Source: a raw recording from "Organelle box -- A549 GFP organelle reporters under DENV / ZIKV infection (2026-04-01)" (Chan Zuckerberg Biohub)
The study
Live A549 human lung adenocarcinoma cells, each well carrying one GFP-tagged organelle marker (SEC61B, TOMM20, EEA1 or CLTA), were imaged in 3D every 6 h on a spinning-disk confocal, uninfected or after adding Dengue or Zika virus, in two replicate wells each. The collection allows organelles to be compared across these conditions.

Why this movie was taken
It is one of 16 Zika fields with the TOMM20 marker (wells B5, B6); this one is from well B6. Nobody chose it for what it shows. Left panel: GFP-TOMM20, marking the mitochondrial outer membrane, as a maximum projection that may not span the cells' whole depth, gamma 0.7, fixed contrast; the brightest parts can saturate. Right panel: label-free phase of the same field, one plane, reconstructed from brightfield. 0.352 µm per pixel. Four frames, at 0, 6, 12 and 18 h after the first; filming began a few hours after virus was added, exact delay and dose not given. No channel reports which cells are infected. Cells can move, divide or detach unseen between frames. Bleaching, drift and focus are uncorrected.

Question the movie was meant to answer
Do the distribution, shape or brightness of the mitochondria, and the cells' appearance in phase, change over 18 h in a Zika-exposed well, and in which cells?

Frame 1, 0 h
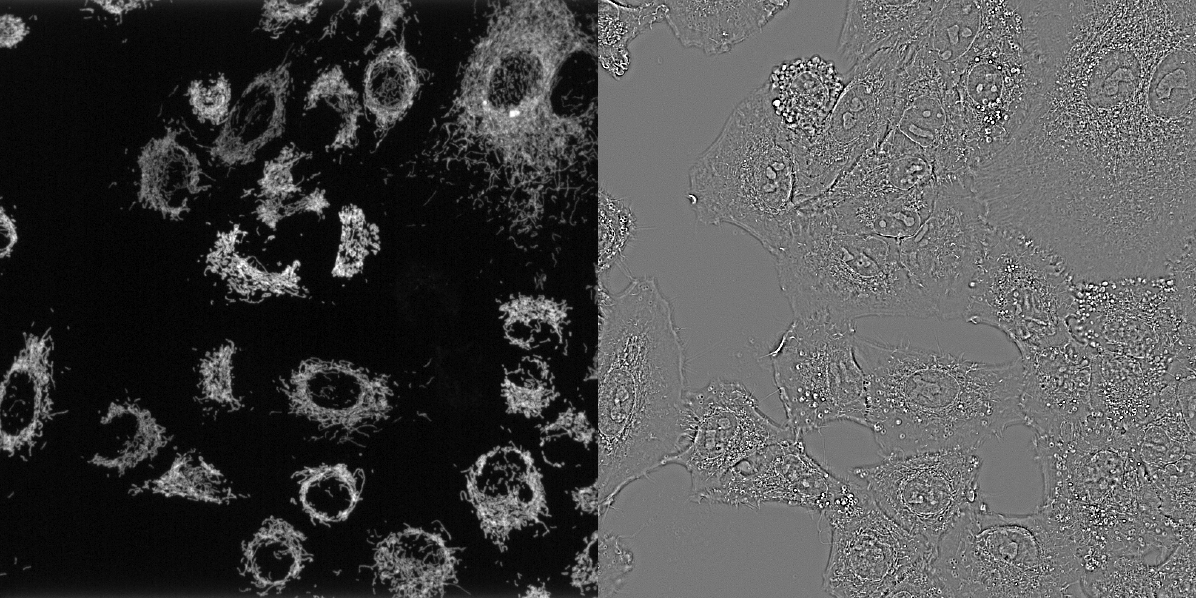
A549 cells, an epithelial line from a human lung tumour, form a patchy sheet here. Their mitochondria are tubules that fuse, divide and travel along microtubules, and GFP-TOMM20, part of the import receptor on the outer membrane, outlines them. Zika virus replicates on remodelled ER membranes, which contact mitochondria. In other work, Zika has fragmented mitochondria in neural cells by 24 h and elongated them in liver-derived Huh7 cells (PMC7785723), and mitochondria also carry MAVS, the antiviral signalling adaptor. The series asks whether these networks shift as infection could progress.

Most cells are attached and spread: their mitochondria are threads gathered around the nucleus as rings or one-sided crescents, while phase shows thin cytoplasm extending well beyond them. Cells already differ. A very large, apparently binucleate cell spreads a fine network far outward; one cell near the sheet's centre holds short, swollen or ring-like mitochondria; and a contracted cell at the sheet's margin, its outline covered in refractile beads that could be surface blebs, keeps a compact cluster round its nucleus. Stress, recent division or early death could each produce it. A few cells visible in phase have almost no TOMM20 signal, most likely low reporter expression rather than lost mitochondria. With virus present for hours and no infection marker, this is neither an uninfected baseline nor evidence of infection.

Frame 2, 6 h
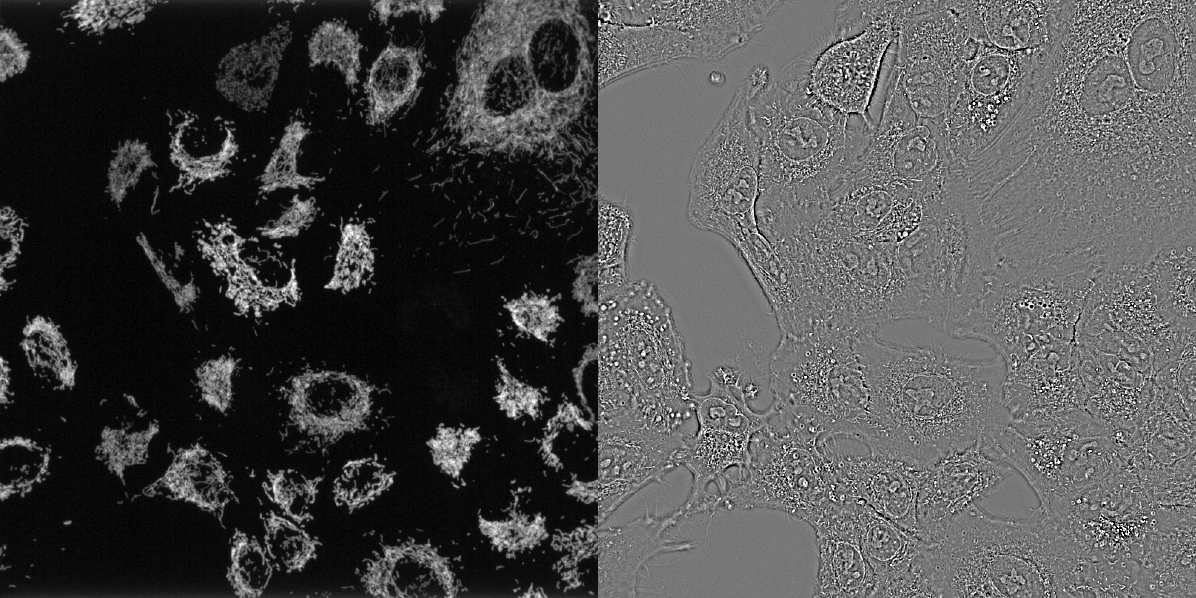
The sheet is growing by division and spreading, and its open ground falls from about 17% to 11% of the field. Below the oval cell, four smaller networks replace two rings. At lower right, one large ring has given way to two caps that together carry about the same TOMM20 signal, and at the open left edge one dim network has become two narrow ones, each beside its own nucleus. All are probably divisions between frames. Near the top, a cell with dim mitochondria has rounded and trails retraction fibres, as cells do on entering mitosis. The beaded round cell has probably respread: a flat cell with an equally bright crescent now lies beside its old site.

Mitochondria also shift without division. Toward the sheet's right side, two neighbours whose networks ringed the nucleus now hold them as dense one-sided caps; each network's spread narrows by about a sixth while its total signal holds, so mitochondria were repositioned rather than lost, and their lengths cannot be read in the packed mass. The oval cell keeps its ring with fewer outlying threads, and the giant cell, now clearly binucleate, keeps a dense network and scattered long mitochondria. ZIKV, crowding, stress or altered cell height remain possible causes.

A large cell at far left that was smooth now contains many vesicles or droplets.

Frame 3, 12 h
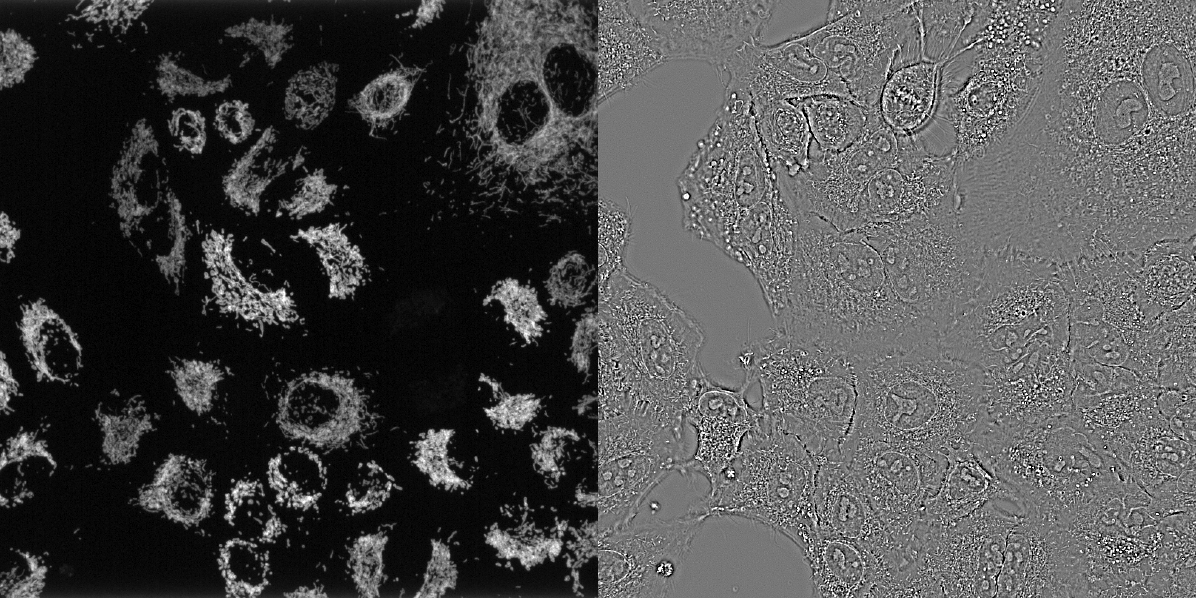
In the four small cells below the oval cell, the mitochondria have come apart: rings of joined threads at 6 h are now strings of separate rods and dots, with roughly twice as many pieces per mitochondrial area, while the total outlined area changes little. Fission has probably outrun fusion. Their nuclei keep clear outlines and nucleoli, so they are not in mitosis, and having probably been born since 0 h they would be early for premitotic fission. Shared lineage, local stress or infection could each explain why they change together. The change is not general: the right-hand cells keep dense one-sided caps, the oval cell keeps its ring, and the giant cell retains long threads, though its farthest mitochondria have thinned by more than half, perhaps drawn inward.

The sheet still divides and closes, so any virus present has not stopped cycling here; open ground is down to about 8%. Near the upper left, the crescent-bearing cell has been replaced by two small rings around paired nuclei; the dim cell rounded at 6 h has probably become two dim, spread neighbours; and at the lower edge a broad ring has become two crescents beside paired nuclei. Another dim cell near the top is now rounded on retraction fibres, with a central band in phase that mitochondria largely avoid, probably a chromosome plate.

The far-left cell has largely lost its vesicles, so that change was reversible; cells at the open edge now show them.

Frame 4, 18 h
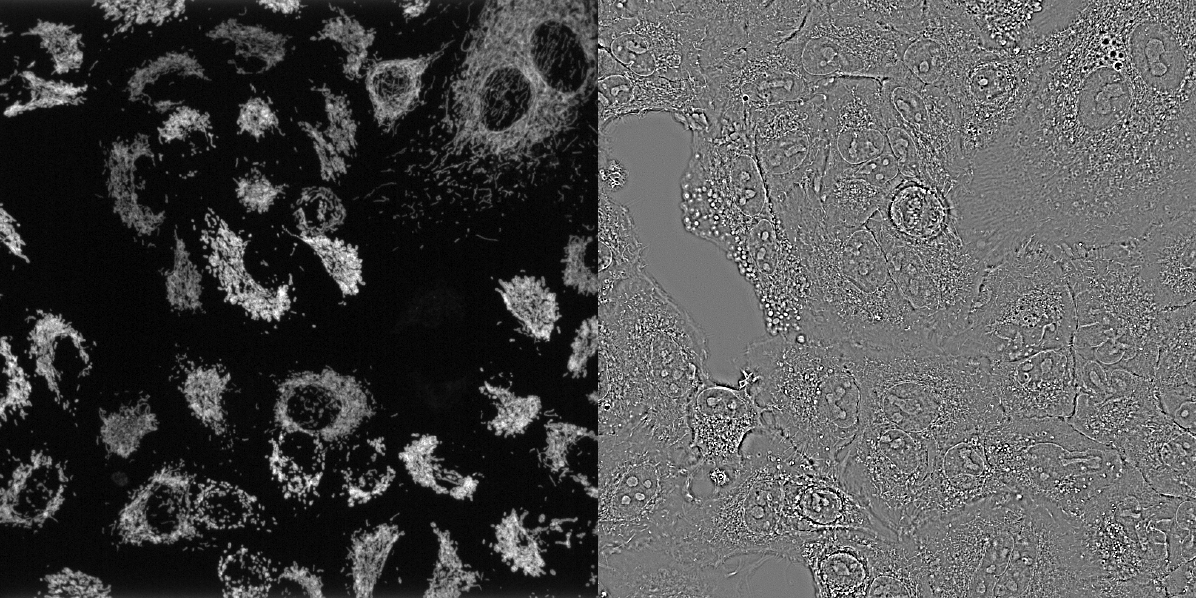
The four fragmented networks below the oval cell have broken up further, into the most separate pieces yet, so fission has stayed ahead of fusion for at least 6 h in this group. The two lower cells have also contracted, with thicker, refractile margins, but keep nuclear outlines and nucleoli, so they have not entered mitosis. Stress or infection could explain this, and preparation for division is still possible. Elsewhere networks hold: the right-hand cells keep one-sided caps, though the upper one has spread again to its 0 h extent, and the oval cell's ring is weighted to one side. Long outlying mitochondria have returned beside the giant cell, so their thinning at 12 h was reversible.

Division continues. The putative daughters near the upper left now hold a cap and a compact clump beside flattened nuclei, fitting respreading. Two networks of matching brightness lie around the site of the cell rounded at 12 h, which has probably divided, and a different cell below it has rounded; it shows no nuclear outline and is probably mitotic. Open ground is down to about 4%.

The giant cell has large vacuoles beside its nuclei, dark in phase where dense nucleoli are bright, so fluid is likelier than lipid. The edge cells' bright vesicles have multiplied. ZIKV causes cytoplasmic vacuolation in some other cells, including muscle precursors (PMC7508361), but stress fits too. Without an infection marker, none of this can be assigned to virus.

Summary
GFP-TOMM20 outlines mitochondria that A549 cells reshape by fusion, fission and transport along microtubules. Zika virus replicates on ER membranes that contact mitochondria, so infection could shift that balance, but so could division, crowding or stress.

At 0 h, most cells hold threads around the nucleus as rings or crescents. By 6 h, two cells toward the right have gathered theirs into dense one-sided caps, still present at 18 h, and several other networks have been replaced by pairs, probably through division. Below the oval cell, four small networks replace two; their mitochondria are broken into separate pieces by 12 h and further by 18 h. The oval cell keeps its ring, later weighted to one side, and the giant binucleate cell keeps long threads throughout. Near the top, cells round up in turn at 6, 12 and 18 h, and pairs appear after the first two. Open ground falls from about 17% to 4% of the field, while vesicles appear in some cells, clearing in one and multiplying at the free edge.

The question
Partly. Mitochondrial shape and distribution change in particular cells: repositioning into caps on the right (0 to 6 h, lasting) and fragmentation in the four cells below the oval cell (6 to 12 h, deepening by 18 h). The oval and giant cells largely keep their networks. Total TOMM20 signal rises by about a quarter, mostly because mitochondria cover more area as cells multiply; signal per mitochondrial area rises only about 7%, so no net bleaching shows. Rounded cells look dimmer, perhaps because the projection misses part of their depth. Phase shows crowding, rounding, edge vesicles and, most clearly at 18 h, vacuoles in the giant cell, but no widespread cell loss. Whether Zika caused any of this is not answered: infected cells are unmarked and filming began after virus was added. One uninfected field from another well also shows caps, rounding cells, edge vesicles, gap closure and rising signal, so these need no virus. Its few ring-shaped networks that were measured were less broken than the four cells here at 18 h, but one field cannot establish a difference.

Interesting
1. Fragmented mitochondria cluster in four neighbouring cells below the oval cell (12 and 18 h), probably two pairs of daughters. This could mean an inherited state, local stress or local viral spread; intact nuclei and recent birth make preparation for division less likely at 12 h. The fragmentation and clustering are convincing; the cause is unknown. Track lineages at ten-minute intervals, then stain the same cells for Zika envelope protein and phospho-histone H3.

2. Vesicles fill the far-left cell at 6 h and largely clear by 12 h, but multiply in other edge cells by 18 h. They could be lipid droplets, macropinosomes or surface blebs, perhaps favoured by a free edge. I am fairly sure of the change, not of their identity. Test with a neutral-lipid dye, fluorescent dextran and a membrane dye, in infected and uninfected wells.

3. The giant binucleate cell keeps long mitochondria while some smaller neighbours gather or fragment theirs. Its farthest mitochondria thin at 12 h and return by 18 h. Spread area or polyploidy might favour elongation; one cell makes this weak evidence. Compare mitochondrial length with cell area and DNA content, and confine cells on micropatterns.

